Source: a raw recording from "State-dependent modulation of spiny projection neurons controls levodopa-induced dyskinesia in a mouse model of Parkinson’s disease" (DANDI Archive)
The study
The authors ask how acetylcholine release from striatal cholinergic interneurons, and its control by dopamine D2 receptors, differs between unlesioned mice, parkinsonian (6-OHDA-lesioned) mice and lesioned mice made dyskinetic with levodopa.

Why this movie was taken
It is one of many recordings, here from an unlesioned wild-type C57BL/6J male, in a collection filming evoked release while the bath drug changed. An acute sagittal slice of dorsolateral striatum expresses virally delivered GRAB-ACh3.0, which brightens with extracellular acetylcholine (two-photon, 920 nm). Columns are three separate trials at one site, left to right: no drug, 10 µM quinpirole (D2 agonist; 10 min later), 10 µM sulpiride (D2 antagonist; 31 min after the first). Washout between drugs is not stated, and the field can shift between trials. Top row: lightly smoothed fluorescence. Bottom row: more heavily smoothed dF/F against each trial's own pre-stimulus mean, -10% (black) to +38% (white), detector background not subtracted. Contrast is shared across columns. All trials receive 20 pulses at 20 Hz from 4.9 to 5.9 s, from an electrode about 200 µm away, outside the field. There are 75 frames, about 0.2 s each, over 14.77 s; pixels 0.173 µm before 2.25-fold enlargement. Line-by-line scanning can produce a straight band in the first frame after the stimulus. Motion and bleaching are uncorrected. No structures are labelled.

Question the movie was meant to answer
Does sensor fluorescence change around the stimulation, with what timing and size, and does this differ between the three bath conditions?

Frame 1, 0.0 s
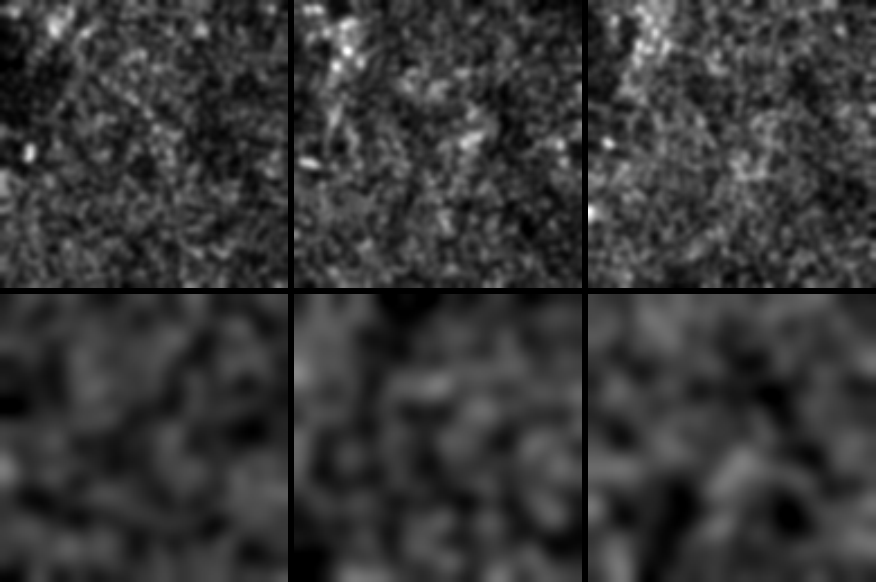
This 22 µm patch of dorsolateral striatum is mostly neuropil, the mesh of fine axons, dendrites and glial processes among the striatal cells. Cholinergic interneurons are only a percent or two of striatal neurons, but their dense axons supply most of the local acetylcholine, and acetylcholinesterase clears it quickly. GRAB-ACh3.0, a modified muscarinic receptor on the membranes of expressing cells, brightens when it binds that acetylcholine. D2 receptors on the interneurons normally restrain firing and release. The pulse train should excite cholinergic axons and also dopamine axons, so evoked dopamine could curb the acetylcholine release it accompanies. Quinpirole should strengthen that brake and sulpiride lift it, making a smaller and a larger transient the respective predictions.

For now the tissue is at rest, almost five seconds before stimulation. Sensor-bearing membrane gives a fine, grainy signal, with a brighter patch and small puncta that recur, slightly displaced, across the trials; these probably reflect dense expression or autofluorescence rather than release. The dF/F maps hover around zero in all three conditions, and their mottling is probably mostly photon noise. Because each trial is scaled to its own baseline, these maps cannot show whether either drug changed resting acetylcholine tone.

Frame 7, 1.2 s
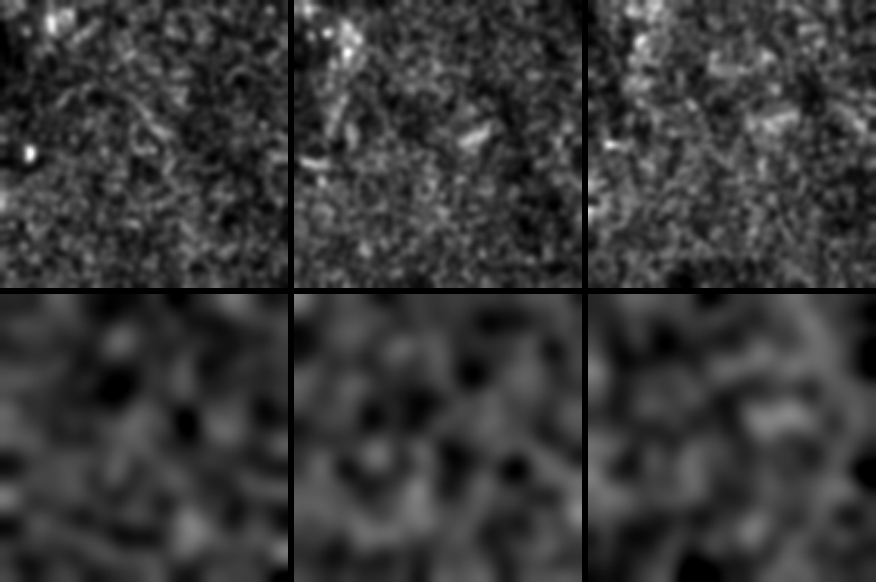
The tissue stays at rest in all three conditions, with no spontaneous, field-wide rise in acetylcholine. Cholinergic interneurons often keep firing on their own in slices, so some release may well continue. Here, though, any such release is too small, too brief or too steady to stand out from a baseline that is itself defined as zero: the dF/F mottling rearranges at nearly every frame and builds nowhere.

The strongest local change is under sulpiride, where a short, elongated patch of membrane brightens in the latest frame. It is tempting to read this as release freed from D2 inhibition, but one frame cannot support that. A similar bright structure recurs in the quinpirole trial, so the patch is more probably a sensor-rich process shifting slightly into focus, or noise. This flicker sets the size that an evoked transient must exceed, ideally across the whole neuropil and for several frames.

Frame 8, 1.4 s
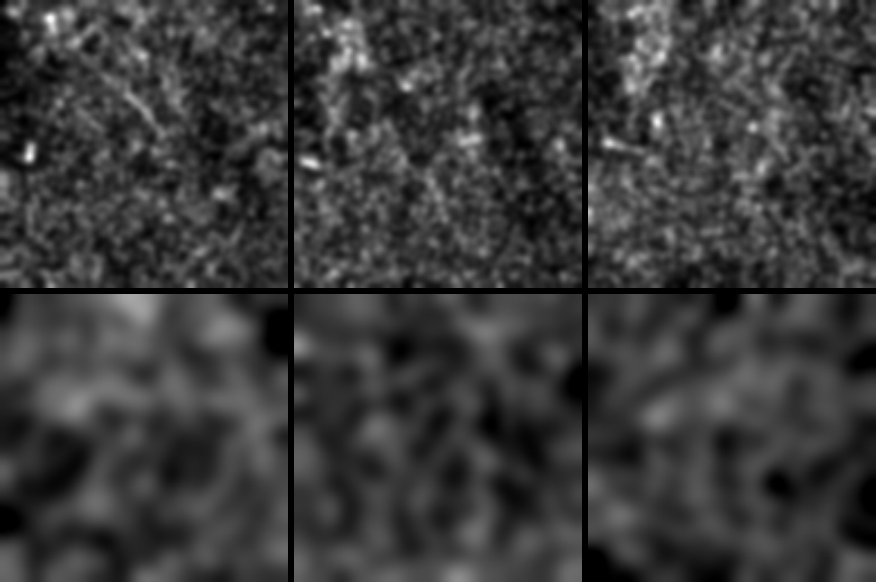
The tissue is still at rest, and the local brightening under sulpiride has already faded, which weakens further any reading of it as disinhibited release. In other work GRAB-ACh3.0 takes roughly half a second or longer to dim after acetylcholine is removed, so a real release site should leave a tail in a frame only 0.2 s later. The short process in the quinpirole trial dims just as abruptly, as expected of noise or a small focus shift.

Without drug, the upper part of the neuropil now reads somewhat above baseline while patches below it dip. A spontaneous puff of acetylcholine from a tonically firing interneuron could do this, but so could photon noise or slight tissue movement, and a single frame cannot separate them. A thin, straight process, probably a sensor-bearing neurite, stands out slightly more clearly there, marking structure rather than release.

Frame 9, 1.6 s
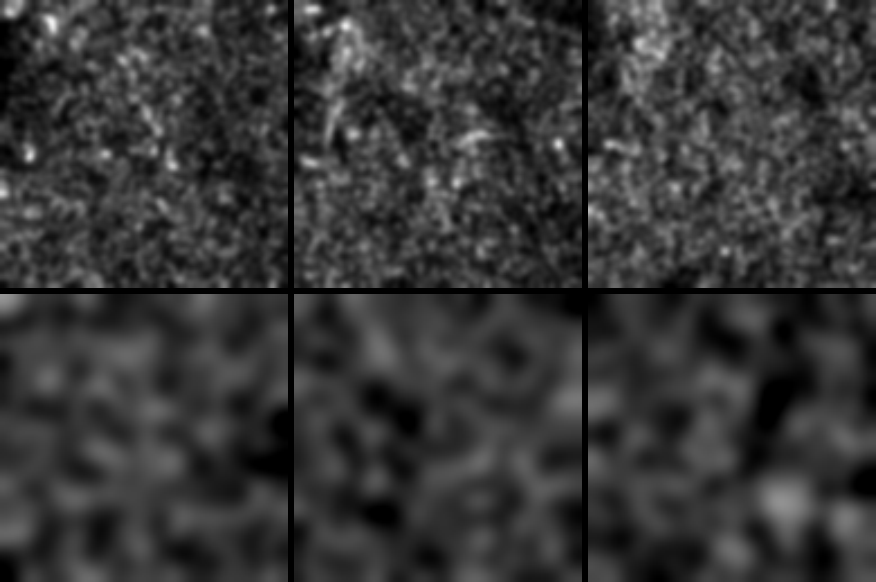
The tissue remains at rest, and the no-drug trial now settles its ambiguity: the rise across its upper neuropil has flattened within 0.2 s. Acetylcholinesterase could clear a small puff that fast, but GRAB-ACh3.0 would probably still be partly bound and glowing, so noise or slight movement explains the rise better than spontaneous release.

Under sulpiride, a new spot a few micrometres wide stands above baseline, beside an equally strong dip and away from the earlier patch. Spontaneous release could brighten the sensor locally, but it would not darken neighbouring membrane within one frame; paired gains and losses suit photon noise, perhaps exaggerated where the baseline is dim. In the no-drug trial, the thin neurite now appears as a broken row of puncta, while short processes sharpen in the quinpirole trial. Sparse photons or small focus shifts would do both, without any change in acetylcholine.

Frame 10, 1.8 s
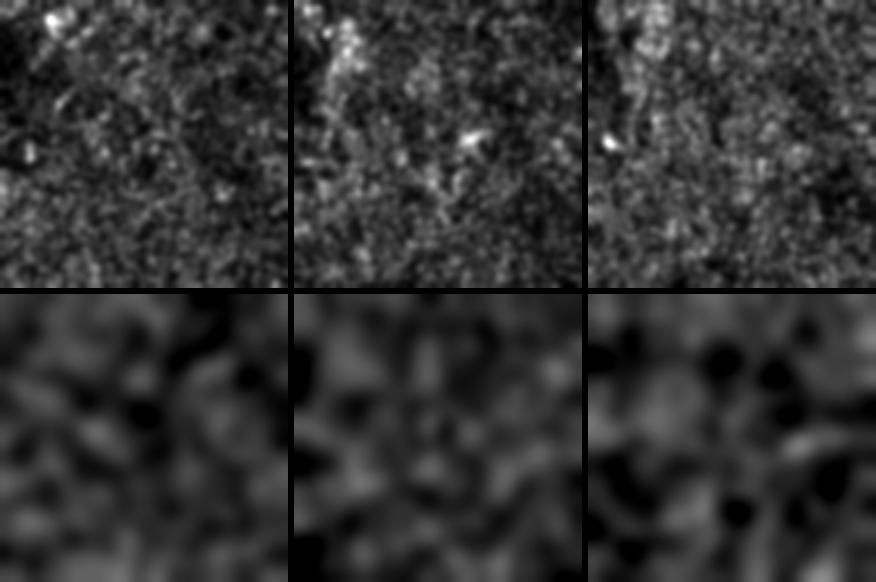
The tissue is still at rest, and the spot under sulpiride has vanished within 0.2 s, which supports noise over a release site whose sensor should still be partly bound. Several small pits below baseline now dot that same trial, with a short raised streak beside one of them. A real fall in resting acetylcholine would probably dim the neuropil broadly and no faster than the sensor unbinds, so these scattered pits carry no sign of a drug effect on tone.

One compact punctum under quinpirole and another under sulpiride brighten sharply in the fluorescence, yet barely lift the dF/F map. Each is only about a micrometre wide, so the heavier smoothing dilutes it, and an already bright baseline there would shrink the fractional change further. Sensor-rich membrane or an autofluorescent granule shifting in focus is more likely than a local burst of acetylcholine; persistence over the next frames would be needed to argue otherwise.

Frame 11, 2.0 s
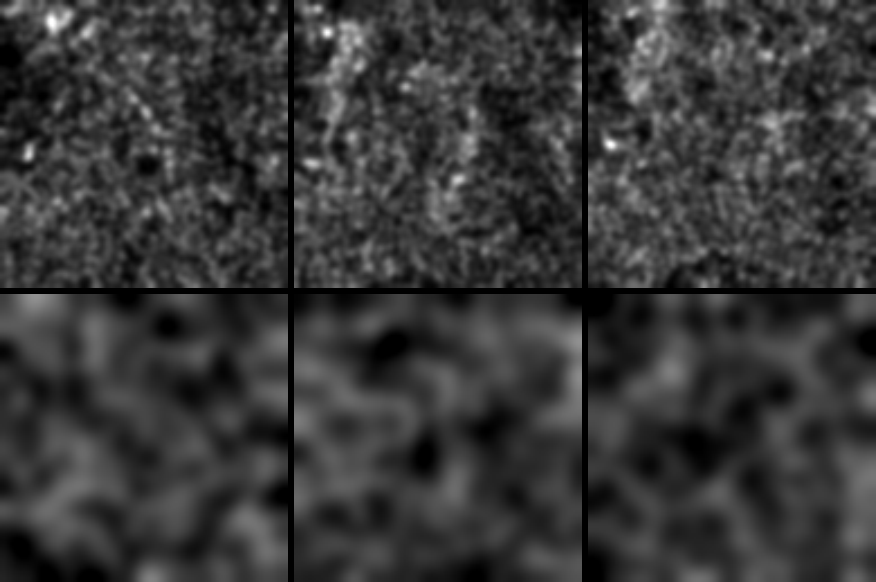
The tissue is still at rest, and the persistence test set in the last note now splits the two puncta. Under sulpiride, the punctum stays in place and bright, yet the dF/F map shows no matching peak. A lasting acetylcholine source should raise the sensor above its own baseline, so this is more probably a standing structure, such as sensor-rich membrane or an autofluorescent granule. Under quinpirole, the compact punctum gives way to a broken chain of spots along what is probably a sensor-bearing process. Photon noise or a slight focus shift would do that; one release site would more likely dim in place.

The pits and raised streak under sulpiride have mostly rearranged within 0.2 s, again without a broad fall in signal. In the no-drug trial the thin neurite shows again as a row of puncta, so it is recurring anatomy. No condition shows a coordinated rise in acetylcholine.

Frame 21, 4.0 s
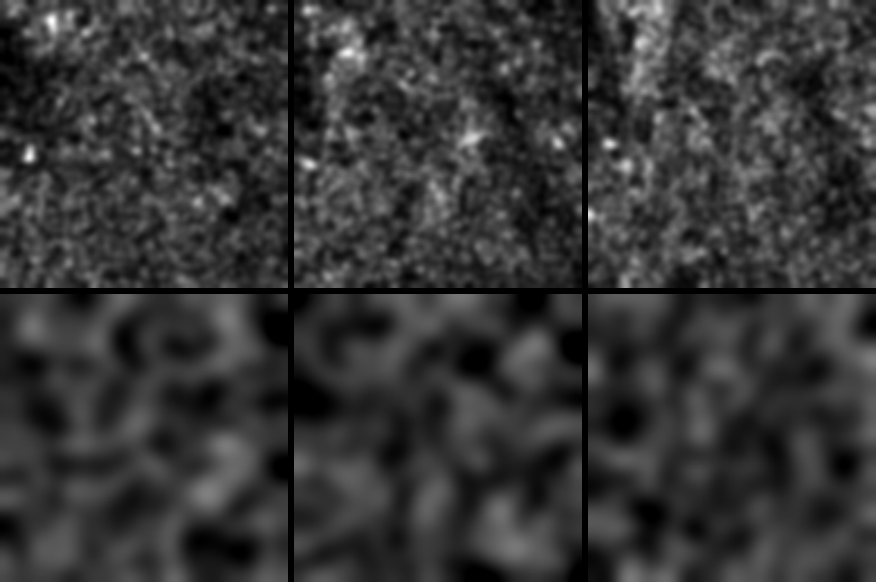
The tissue stays at rest through these two seconds, and acetylcholine shows no visible build-up in any condition less than a second before the pulses. Normalising each trial to its own baseline would hide a constant tone, but not a clear drift within it. The maps neither climb nor sink together, so any tonic interneuron release is steady or below detection, and bleaching or drift is too weak to see by eye. A localised rise in the lower neuropil without drug at 2.4 s has dispersed by 2.6 s, too briefly for a convincing release site.

What lasts is anatomy. The bright patch and edge puncta keep their places. Under quinpirole, a process in the middle of the field repeatedly appears as short, branching segments, strengthening the earlier reading of its spots as a sensor-bearing neurite seen through sparse photons. Neither D2 drug has produced recognisable spontaneous transients, which leaves its effect on evoked release untested.

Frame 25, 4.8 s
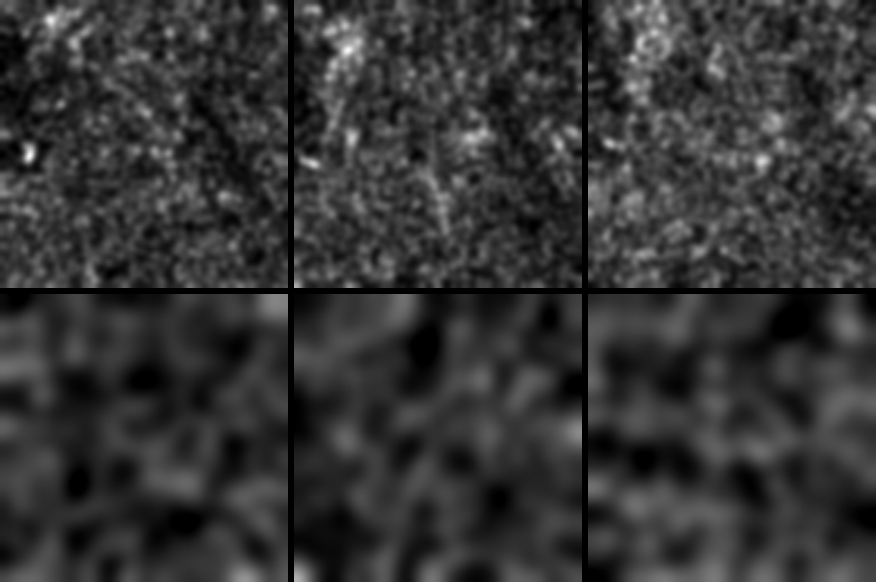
The tissue is still at rest in what is probably the last frame before the pulses, and acetylcholine shows no build-up in any condition. Without drug, one side of the neuropil rose above baseline at 4.2 s while the other dipped, but both levelled within 0.2 s, too fast for sensor still holding acetylcholine. Under sulpiride, a small bright spot at 4.2 s and the dark bands now crossing the map are equally short-lived. Even with D2 receptors blocked, then, any ongoing release stays below what this sensor resolves here.

The anatomy is becoming clearer. The no-drug neurite traced a thin, continuous arch at 4.6 s before breaking up again, and under quinpirole the mid-field process now runs as a fine, straight strand. Neither leaves a matching, lasting rise in dF/F, so both are probably sensor-bearing processes. The trials enter stimulation with similarly flat baselines, though their absolute acetylcholine tone may still differ.

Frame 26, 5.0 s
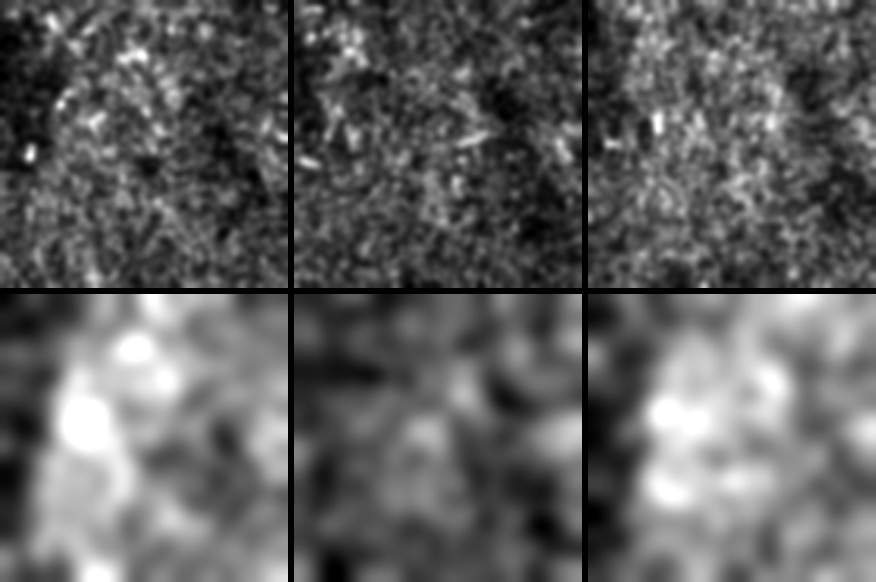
Cholinergic axons are now releasing acetylcholine: within the first few pulses, GRAB-ACh3.0 brightens across most of the neuropil without drug and under sulpiride, by about 16–17% on average, far more than the baseline flicker. The few saturated patches may lie near active release sites or in responsive, sensor-rich membrane. One side stays near baseline, perhaps because it was scanned before the pulses or holds little sensor; the next frame should help decide.

Under quinpirole, release is reduced but present. The sensor rises by about 5%, roughly a third of the no-drug response yet several times the trial's baseline fluctuation. This fits D2 receptors restraining release, probably through Gi/o proteins that limit calcium entry at cholinergic terminals. The strong response in the later sulpiride trial argues against simple rundown, although field shifts remain possible.

Sulpiride's rise is broad but no larger on average than the no-drug one. Evoked dopamine has probably had too little time to engage its D2 brake, leaving little inhibition yet for sulpiride to lift.

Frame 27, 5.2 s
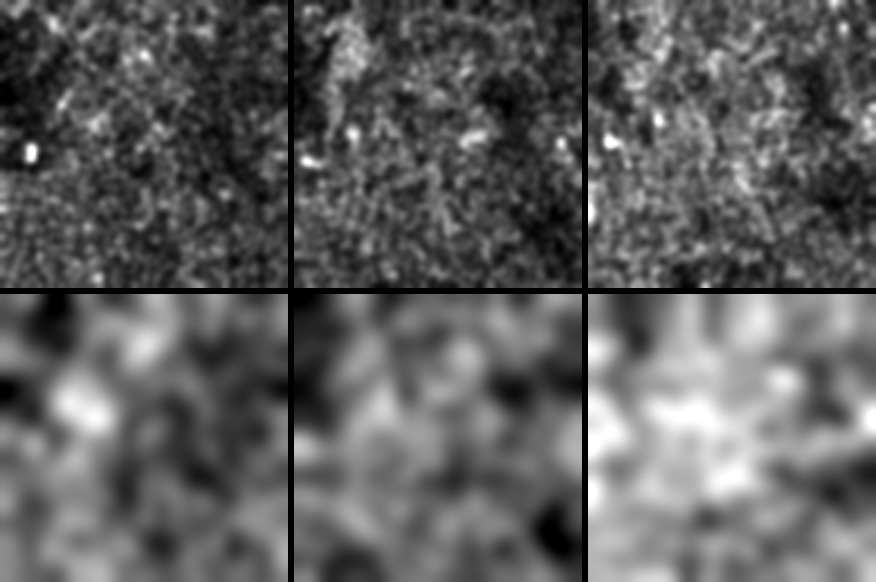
Acetylcholine signals now diverge between the trials although the pulses continue. Without drug, the mean response roughly halves, from about 17 to 9%, and its strongest patches lie near the 5.0 s peak. Under sulpiride it holds near 19% and reaches the formerly dark edge. That fill-in suggests the edge was scanned before the first pulse; without drug, part of it stays low, perhaps with little sensor.

An early burst followed by decline is what dopamine acting on D2 receptors would produce: it would curb later release, and sulpiride would lift that brake. Vesicle depletion or muscarinic autoinhibition with clearance could also cause the decline, but sulpiride's sustained signal makes a D2 contribution more likely.

Under quinpirole, acetylcholine is still building, broadly across the neuropil. Its mean of about 9% is this trial's highest so far and now equals the falling no-drug signal. The agonist has therefore cut the opening burst without abolishing release, leaving a smaller, slower rise. With one trial each, field shift remains possible. The quick no-drug fall also weakens my earlier use of slow sensor unbinding to dismiss brief baseline rises.

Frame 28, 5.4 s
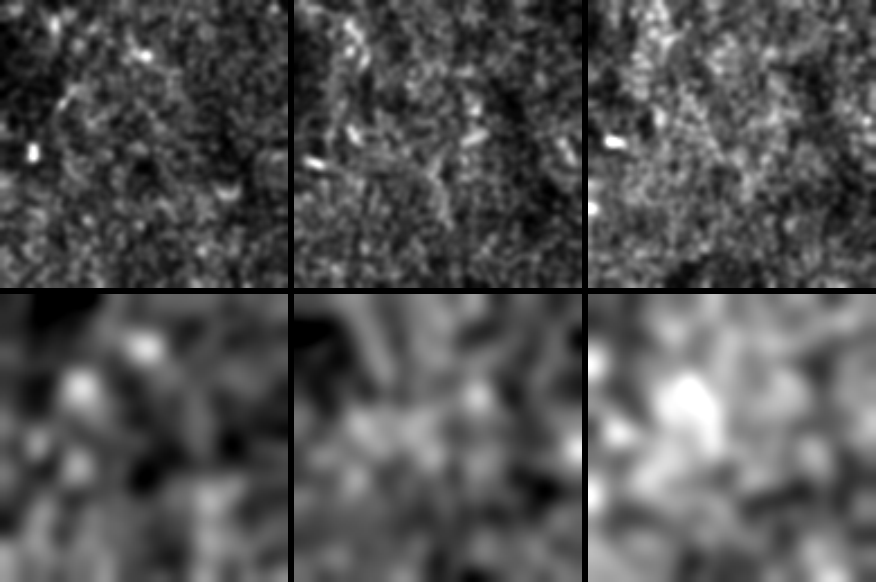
Without drug, the neuropil keeps losing its acetylcholine signal with the pulses only about half delivered, so release no longer keeps pace with clearance. The mean response is down to about 4%. The two strongest remaining foci have held their places since 5.2 s, outlasting ordinary flicker, and lie over bright parts of the fluorescence, including the neurite. They could mark nearby release sites or sensor-rich membrane shifting in focus.

Quinpirole's broad response has begun to decline too, but at nearly 7% it now exceeds the faded no-drug signal. The difference between them was therefore mainly in the opening burst: the agonist would engage D2 receptors before the first pulse, whereas endogenous dopamine needs time to act.

With D2 receptors blocked, acetylcholine stays high across the field, near 15% on average, around a saturated core. Yet much of the surrounding neuropil has dimmed somewhat; if that continues, a D2-independent process such as vesicle depletion or muscarinic autoinhibition probably contributes too.

The fine structures are also beginning to shift in all three trials, so local gains and losses now need more caution than the field-wide signal.

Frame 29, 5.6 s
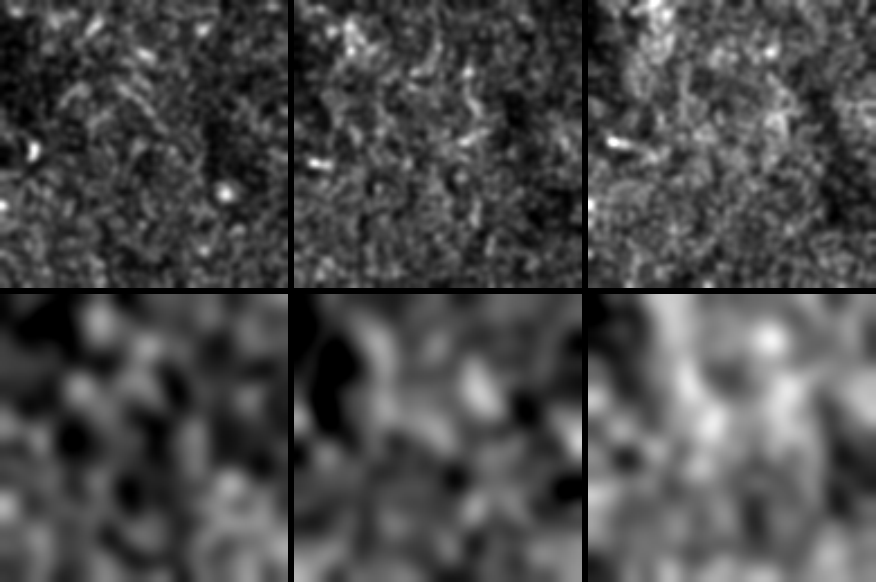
Acetylcholine is now falling in every trial, even with D2 receptors blocked, although about a third of the pulses are still to come. Under sulpiride the mean drops to about 12% and the saturated core breaks into a lower, branching ridge. This second step down strengthens the case for a D2-independent limit, such as vesicle depletion or muscarinic autoinhibition, with clearance of what is released. The signal still exceeds the other trials across most of the field, so sulpiride seems to slow the decline rather than abolish it.

Without drug the mean is only 2–3%, and under quinpirole about 4%, patchier than before. One quinpirole focus persists over the mid-field process, where local release and a small focus shift are both possible.

The tissue itself is moving during the train. In all three trials the same corner falls below baseline while structures beside it shift, and without drug a bright punctum appears low in the field where there was little before. Release would not darken and brighten fixed neighbouring structures like this. The no-drug foci weaken at the same time, so they need not mark privileged release sites.

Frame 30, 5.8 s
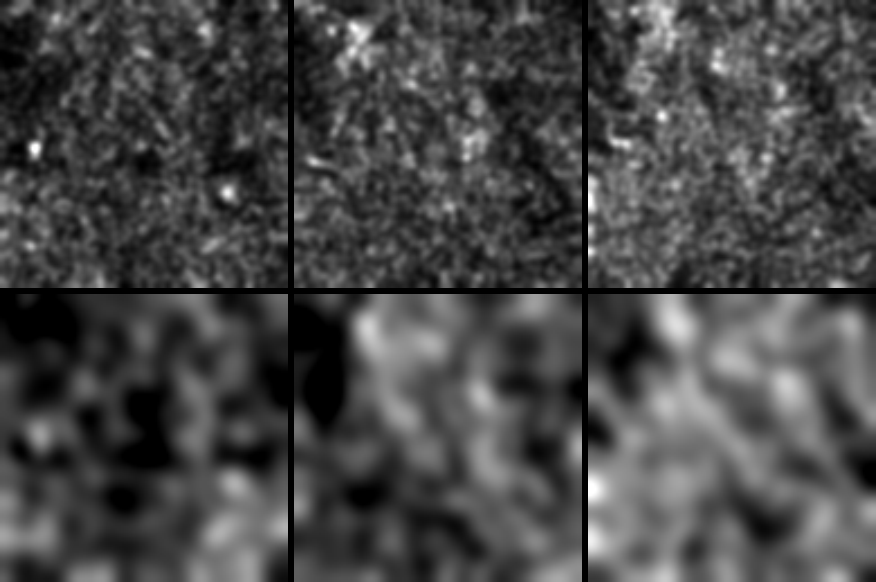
With the last pulses arriving, release has almost stopped outpacing clearance without drug: the mean response is only about 1%, over a third of the neuropil is at or below baseline, and a lower patch stays raised. A dopamine-driven pause could push acetylcholine under its resting level, but the neurite beneath the central dips has also faded, and the fine structures have now largely shifted in all three trials. Displacement is therefore the likelier cause of the dips.

Quinpirole's response has more than halved from its peak but holds near 4%, above the no-drug signal. D2 receptors held active from the start probably lower release per pulse, which could spare vesicles and leave more for late pulses; one trial cannot establish that, and movement may contribute.

Under sulpiride, acetylcholine remains the highest and most widespread at about 10%, though its brightest foci have softened into diagonal ridges with darker gaps. The sharp new peak at one edge lies over bright puncta, so movement could explain it. The slow decline still fits a lifted D2 brake with a second, D2-independent limit.

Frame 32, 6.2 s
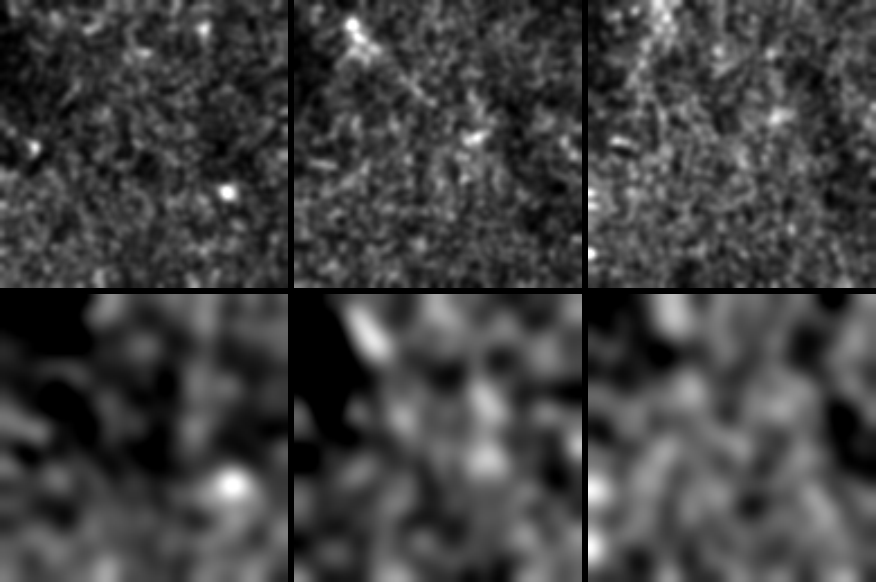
The pulses have now ended, and under sulpiride clearance is overtaking acetylcholine release: the broad signal steps down at 6.0 and 6.2 s, to about 6%, yet most of the neuropil stays above baseline. There is no abrupt drop when stimulation stops, probably because late pulses were adding little and because GRAB-ACh3.0 unbinds slowly enough to leave a tail. Acetylcholinesterase is presumably removing what remains, although residual release after the train would look similar.

Without drug, the neuropil is on average back near baseline and shows no rebound release. The sharp focus at 6.2 s is the punctum that emerged at 5.6 s and was dimmer at 6.0 s, so a focus shift explains it better than acetylcholine. Under quinpirole a small mean excess of 2–3% remains, but its brightest foci cover the bright patch and mid-field process, and one borders a strong dip.

The displacement that began during the train is now essentially complete in all three trials, about a third of a micrometre sideways and probably also in depth. Stimulation itself may have moved the tissue, by swelling active cells or by a force at the electrode; the recording cannot tell which.

